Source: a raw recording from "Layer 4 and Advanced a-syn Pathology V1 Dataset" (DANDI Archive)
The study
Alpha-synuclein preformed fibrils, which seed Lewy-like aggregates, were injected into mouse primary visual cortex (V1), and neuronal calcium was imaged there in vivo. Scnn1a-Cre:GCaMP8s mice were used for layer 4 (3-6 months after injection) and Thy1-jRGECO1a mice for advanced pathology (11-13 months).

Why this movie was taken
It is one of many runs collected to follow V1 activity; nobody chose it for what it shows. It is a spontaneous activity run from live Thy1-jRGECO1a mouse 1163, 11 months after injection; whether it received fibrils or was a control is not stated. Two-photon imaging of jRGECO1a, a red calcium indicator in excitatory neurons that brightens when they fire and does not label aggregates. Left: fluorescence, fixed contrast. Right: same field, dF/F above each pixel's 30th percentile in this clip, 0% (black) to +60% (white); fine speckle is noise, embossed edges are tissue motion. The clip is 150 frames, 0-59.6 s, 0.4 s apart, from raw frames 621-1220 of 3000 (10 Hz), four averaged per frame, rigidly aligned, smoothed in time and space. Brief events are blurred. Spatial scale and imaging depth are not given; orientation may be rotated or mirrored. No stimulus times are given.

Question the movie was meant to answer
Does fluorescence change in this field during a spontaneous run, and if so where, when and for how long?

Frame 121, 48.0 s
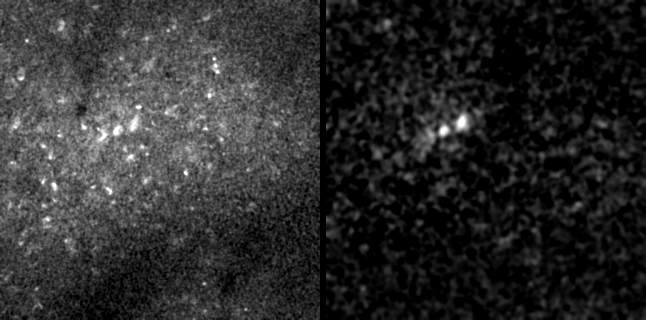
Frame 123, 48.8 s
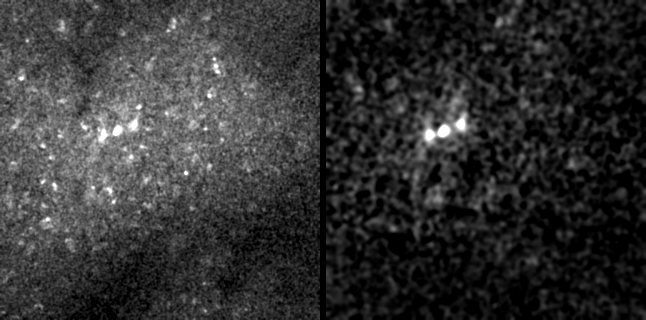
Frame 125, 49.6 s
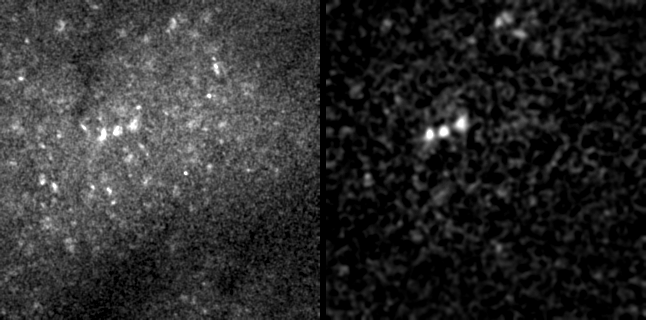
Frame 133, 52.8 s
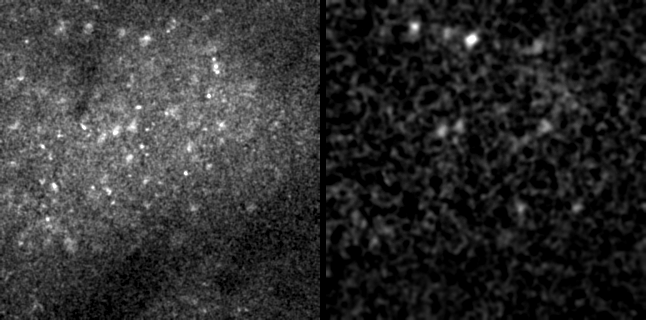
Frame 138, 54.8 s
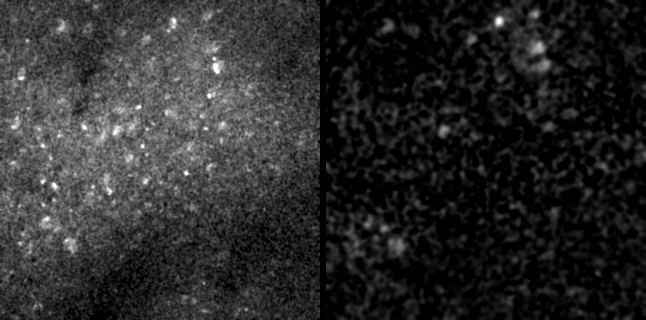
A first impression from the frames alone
The row's middle neuron changes role: a minor partner before the joint event, an independent burster afterward. Seen: at 8.0-8.4 s the row's outer cells carry the signal and the middle cell is weak, and at 14.4 s the outer cell rises without it. At 48.0-49.6 s all three are strong. Afterward the middle cell remains raised at 52.4-52.8 s, returns at 54.8 s and is strong and alone in its row at 57.6 and 59.6 s. Inference: a strong shared event may be followed by a lasting gain in one member's excitability or drive, through short-term potentiation, lost inhibition or a state change. It may also be chance in one clip, since there is only one such transition.

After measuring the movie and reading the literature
One neuron stays active after a shared burst
After three neighbouring neurons in a mouse's visual cortex lit up together, the middle one stayed active, brightening again and again for the last ten seconds of the clip, but this was seen once and spells like it occur without a shared burst, so nothing shows that the shared burst caused it.

What cannot be tested comes first. The claim that a shared event changed one neuron's role needs many events, the raw 10 Hz data and a record of running or pupil. Here there is one cell, one transition and one clip, and the clip ends before the activity does.

What is seen is solid. Three neighbouring excitatory neurons lie in a row in this V1 field. The middle one is quiet for 47 s (mean dF/F 0.04; 1 of 118 frames above 0.25) apart from modest rises, mostly in the row's events. At 48-50 s all three are strong. For the next 9 s the middle cell stays raised (mean 0.35; 21 of 23 frames above 0.25), peaking again near 53, 55, 57 and 59.6 s while its neighbours fade. ROI size, neuropil factor, regression on the neighbours, drift and constant puncta do not explain it. Averaging and smoothing could have merged separate bursts, so continuous firing and a burst train are not separable. Isolated events halve in about 0.8 s, so renewed firing is the fair inference. 'Minor partner' is only partly right: at 11.2 s the middle cell was the strongest of the three.

The causal reading remains undecided. For it: the middle cell has the cleanest step of 34 cells, it starts with the row's strongest event, and in 3 of 3 movies with both kinds of event, cells in joint events stay slightly higher afterwards than cells in lone events (permutation p 0.065, 0.19 and 0.02). Against it: four weaker row events left no lasting rise; a gain >=0.15 followed 1 of 9 joint and 7 of 56 lone events in this clip; only one of three members stayed active; and a cell about 95 px away gained more. A gain as large as this is expected somewhere among 34 independent cells in 12% of shifted data sets. Concentrated spells occur in 4 of 34 cells here and in 3 of 4 other movies, one starting with no active neighbour.

A wider rise in activity at the same time is possible but not shown: 5 of 34 cells rose, none fell as much, p=0.09.

No source paper was found; the record is silent. The nearest opened paper, PMC9197391, raised excitability by minutes of imposed co-stimulation in V1 slices; only a single spontaneous instance is left as new. The mouse's treatment is unknown, so nothing links this to fibrils. I commit to an ordinary active spell, about 83%, with its cause untested.

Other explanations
1. The joint event caused a lasting gain in the middle cell (potentiation, excitability, lost inhibition): about 14%. For: timing and size of the event; in 3 of 3 movies that have both kinds, cells in joint events stay higher afterwards than cells in lone events (differences 0.068, 0.040, 0.092; permutation p 0.065, 0.19, 0.02; pooled 0.084, n=39, vs 0.021, n=230, p=0.004). Against: events are not independent and active periods cluster; gain >=0.15 follows only 1 of 9 joint events in this clip against 7 of 56 lone ones; none of the four weaker row events (4.0, 8.4, 11.2, 44.4 s) was followed by a lasting rise (call 44.4 s: baseline at 45.2-46.8 s); of the three members only the middle stays raised.
2. Artefact (drift, focus, neighbour bleed, neuropil, slow sensor, smoothing): about 3%. Smoothing could fill gaps between bursts but cannot create them. A small axial shift favouring one cell is not wholly excluded.
3. Fibril-related hyperactivity: not testable, treatment not stated.

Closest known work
Nearest: PMC9197391 (opened, passages). In V1 slices, repeated co-stimulation of layer 2/3 neurons (10 Hz trains, 1-30 min) raises spontaneous correlation and intrinsic excitability. Same: coactivity, then raised activity. Differs: imposed, lasting minutes, recorded by electrode in slice, and correlation rises, whereas this cell separates from its partners. Left as new: only one spontaneous, uncontrolled instance in vivo.
PMC8376248 (opened, passages): spontaneous ensembles in mouse V1; many members stable, others change over days to weeks. Same: spontaneous groups with changing membership. Differs: days, not seconds.
PMC8643497 (opened, passages): nine months after striatal fibrils, more spontaneous activity and synchrony in somatosensory layer 2/3. Same: fibril model, two-photon. Differs: region, indicator, group rates only.
PMC6181368 (opened, passages): Thy1-jRGECO1a half-decay 110-180 ms after visual responses; lysosomal accumulation, which may explain constant puncta (inference).

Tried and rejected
Neighbour bleed, neuropil, ROI size, drift and whole-field brightness as causes. Finding the same cells in two other clips of mouse 1163. A wider rise of activity as a proven cause: p=0.09, so withdrawn as a claim. 'One continuous spell, not bursts': withdrawn, smoothing can give the same troughs. Joint versus lone events over five movies: same direction in 3 of 3 but not independent. Raw 10 Hz traces, running and pupil: not available. Step detection was checked on the visible case, which it ranked first in its clip.

